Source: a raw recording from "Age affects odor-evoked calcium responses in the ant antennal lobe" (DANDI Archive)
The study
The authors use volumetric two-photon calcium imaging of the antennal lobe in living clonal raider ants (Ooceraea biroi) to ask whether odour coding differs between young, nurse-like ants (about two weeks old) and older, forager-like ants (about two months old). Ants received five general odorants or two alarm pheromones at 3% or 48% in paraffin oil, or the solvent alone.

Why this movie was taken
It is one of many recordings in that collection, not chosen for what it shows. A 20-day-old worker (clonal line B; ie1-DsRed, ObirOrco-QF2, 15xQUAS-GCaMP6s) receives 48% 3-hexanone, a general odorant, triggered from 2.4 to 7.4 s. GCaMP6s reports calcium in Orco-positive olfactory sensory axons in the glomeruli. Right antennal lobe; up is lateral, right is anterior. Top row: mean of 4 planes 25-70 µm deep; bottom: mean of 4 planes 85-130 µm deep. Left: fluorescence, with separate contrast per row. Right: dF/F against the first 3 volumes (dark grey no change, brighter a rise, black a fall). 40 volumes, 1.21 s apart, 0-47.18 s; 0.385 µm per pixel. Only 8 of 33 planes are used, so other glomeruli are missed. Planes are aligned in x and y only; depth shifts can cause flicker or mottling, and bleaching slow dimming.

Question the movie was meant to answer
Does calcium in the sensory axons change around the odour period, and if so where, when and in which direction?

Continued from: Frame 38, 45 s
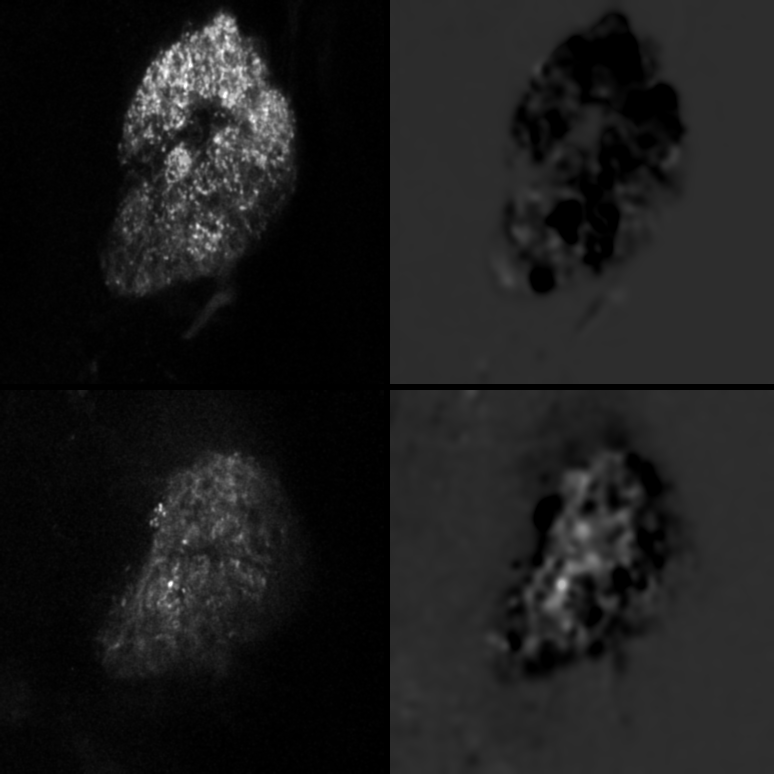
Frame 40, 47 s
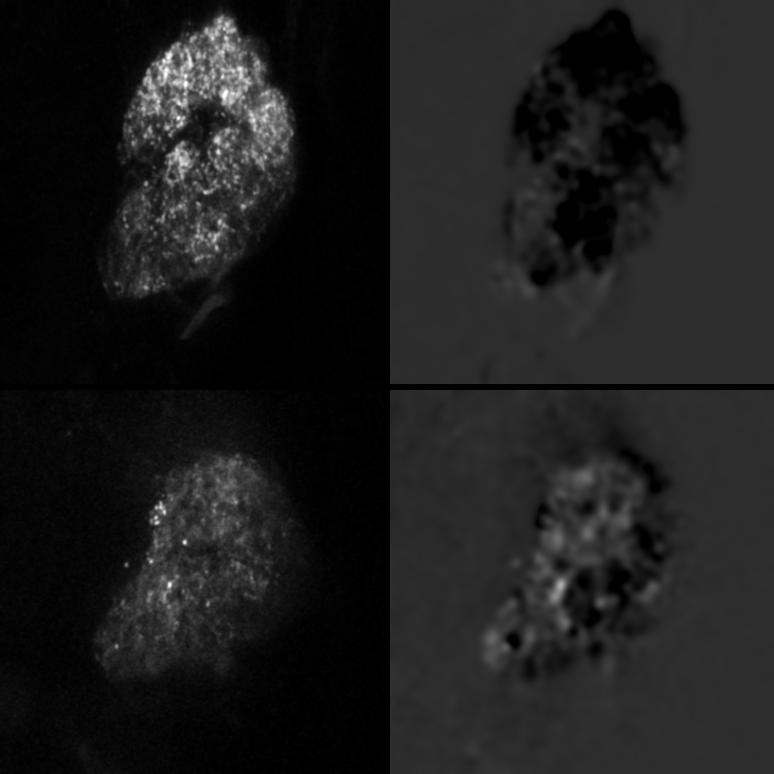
The deep sensory axons end the recording, about 40 s after the trigger ended, with their overall signal back at its starting level and only small patches still raised. The central deep patch fades further by 47 s, consistent with slow calcium removal after firing has largely stopped. Losses elsewhere now outweigh the remaining patches. Bleaching would lower the whole field, so some calcium could persist unseen. The medial-posterior end of the deep lobe brightens around a persistent dark spot at 47 s, but its outline extends again, the cleft softens and the posterior speck returns to a streak. The tissue is therefore probably shifting back, so this is not good evidence of new firing.

Central-medial superficial falls merge into one dark area while the glomeruli beside the core change outline and the strand's signal changes too. Inhibition remains possible but unproven.

Overall, calcium rose in many deep glomeruli and a posterior-medial superficial group when 3-hexanone was given. The rise began within about 3 s of the trigger, peaked near 10 to 11 s, took about 11 s more to halve and far outlasted the odour pulse. Movement and bleaching leave its exact endpoint uncertain.

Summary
Olfactory receptor neurons in the ant's antenna send Orco-positive axons into antennal-lobe glomeruli, where GCaMP6s reports calcium entering their terminals: the lobe's sensory input, not its output. The axons were at rest at 0 s. After the 2.4 s trigger, deep terminals showed at most a faint rise at 3.6 s, strong glomerulus-sized rises at about 5 s, and a nearly continuous response by 6-7 s. Probably odour built up at the antenna and recruited less sensitive receptor types. Superficial terminals responded mainly in a posterior-medial cluster from about 6 s. Mean deep fluorescence peaked at nearly three times baseline around 10-11 s, after the trigger ended at 7.4 s, lost nearly a quarter of that excess by 13 s and half by about 21 s, with different glomeruli fading at different rates. Waning receptor firing, release from internal stores and calcium removal by pumps and exchangers could all shape this decline. The lobe moved abruptly at 25 s and largely returned by 27 s. By 47 s the deep lobe as a whole was back at its starting level, with a few small raised patches, while much of the superficial lobe lay below baseline.

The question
The movie answers this partly. Calcium clearly rose in the sensory axons around the odour period: across much of the deep lobe and in a posterior-medial superficial cluster, absent at 0 s and strong at 7 s. The deep rise was convincing by about 5 s, 2.4 s after the trigger, and persisted at 24 and 33 s. Its exact end is unclear because of movement, depth shifts and possible bleaching. Lateral, central and medial superficial falls at 24, 33 and 47 s do not establish a calcium decrease. No solvent trial was available, so this trial alone cannot show that 3-hexanone caused the rise. But a second 3-hexanone trial in this ant and two under other subject ids also rose in the deep lobe by about 5 s, whereas two alarm-pheromone trials, one in this ant, showed no comparable deep rise. That makes the trigger or airflow alone an unlikely cause. Merged planes prevent counting the responding glomeruli.

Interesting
1. Deep calcium outlasted the trigger by tens of seconds and faded unevenly between glomeruli. Lingering odour, persistent receptor firing, slow clearance or release from internal stores could explain this; in Drosophila receptor-neuron terminals a 5 s odour recruits such stores, and the response lasts roughly 40 to 90 s [PMC3226658]. I am confident of the persistence, which recurs in the other 3-hexanone trials, less so of individual decay rates. Photoionisation measurements of the odour, sensillum recordings, varied pulse lengths and store blockers would separate these causes.

2. Deep input was widespread, whereas superficial input was concentrated posterior-medially. Receptor types responding to 3-hexanone may project unevenly across the lobe. This ant's second trial repeated the pattern more strongly, but in the two trials under other subject ids the superficial rise reached further laterally. I am fairly confident of the regional difference here, not of its generality or cause. Registered whole-lobe imaging of repeated trials at low and high concentrations, with other odorants, would test it.

3. Lateral superficial signal fell below baseline, varied, and ended about a quarter down. The lateral region ended 15 to 33% down in all five comparison recordings, including about 18% in this ant's alarm-pheromone trial, so bleaching or slow drift is the simpler explanation. Receptor inhibition or GABA from local interneurons could add to it, but my confidence in that is low. Solvent trials, a calcium-insensitive reference in the same axons, three-dimensional registration and GABA-receptor blockers would help decide.

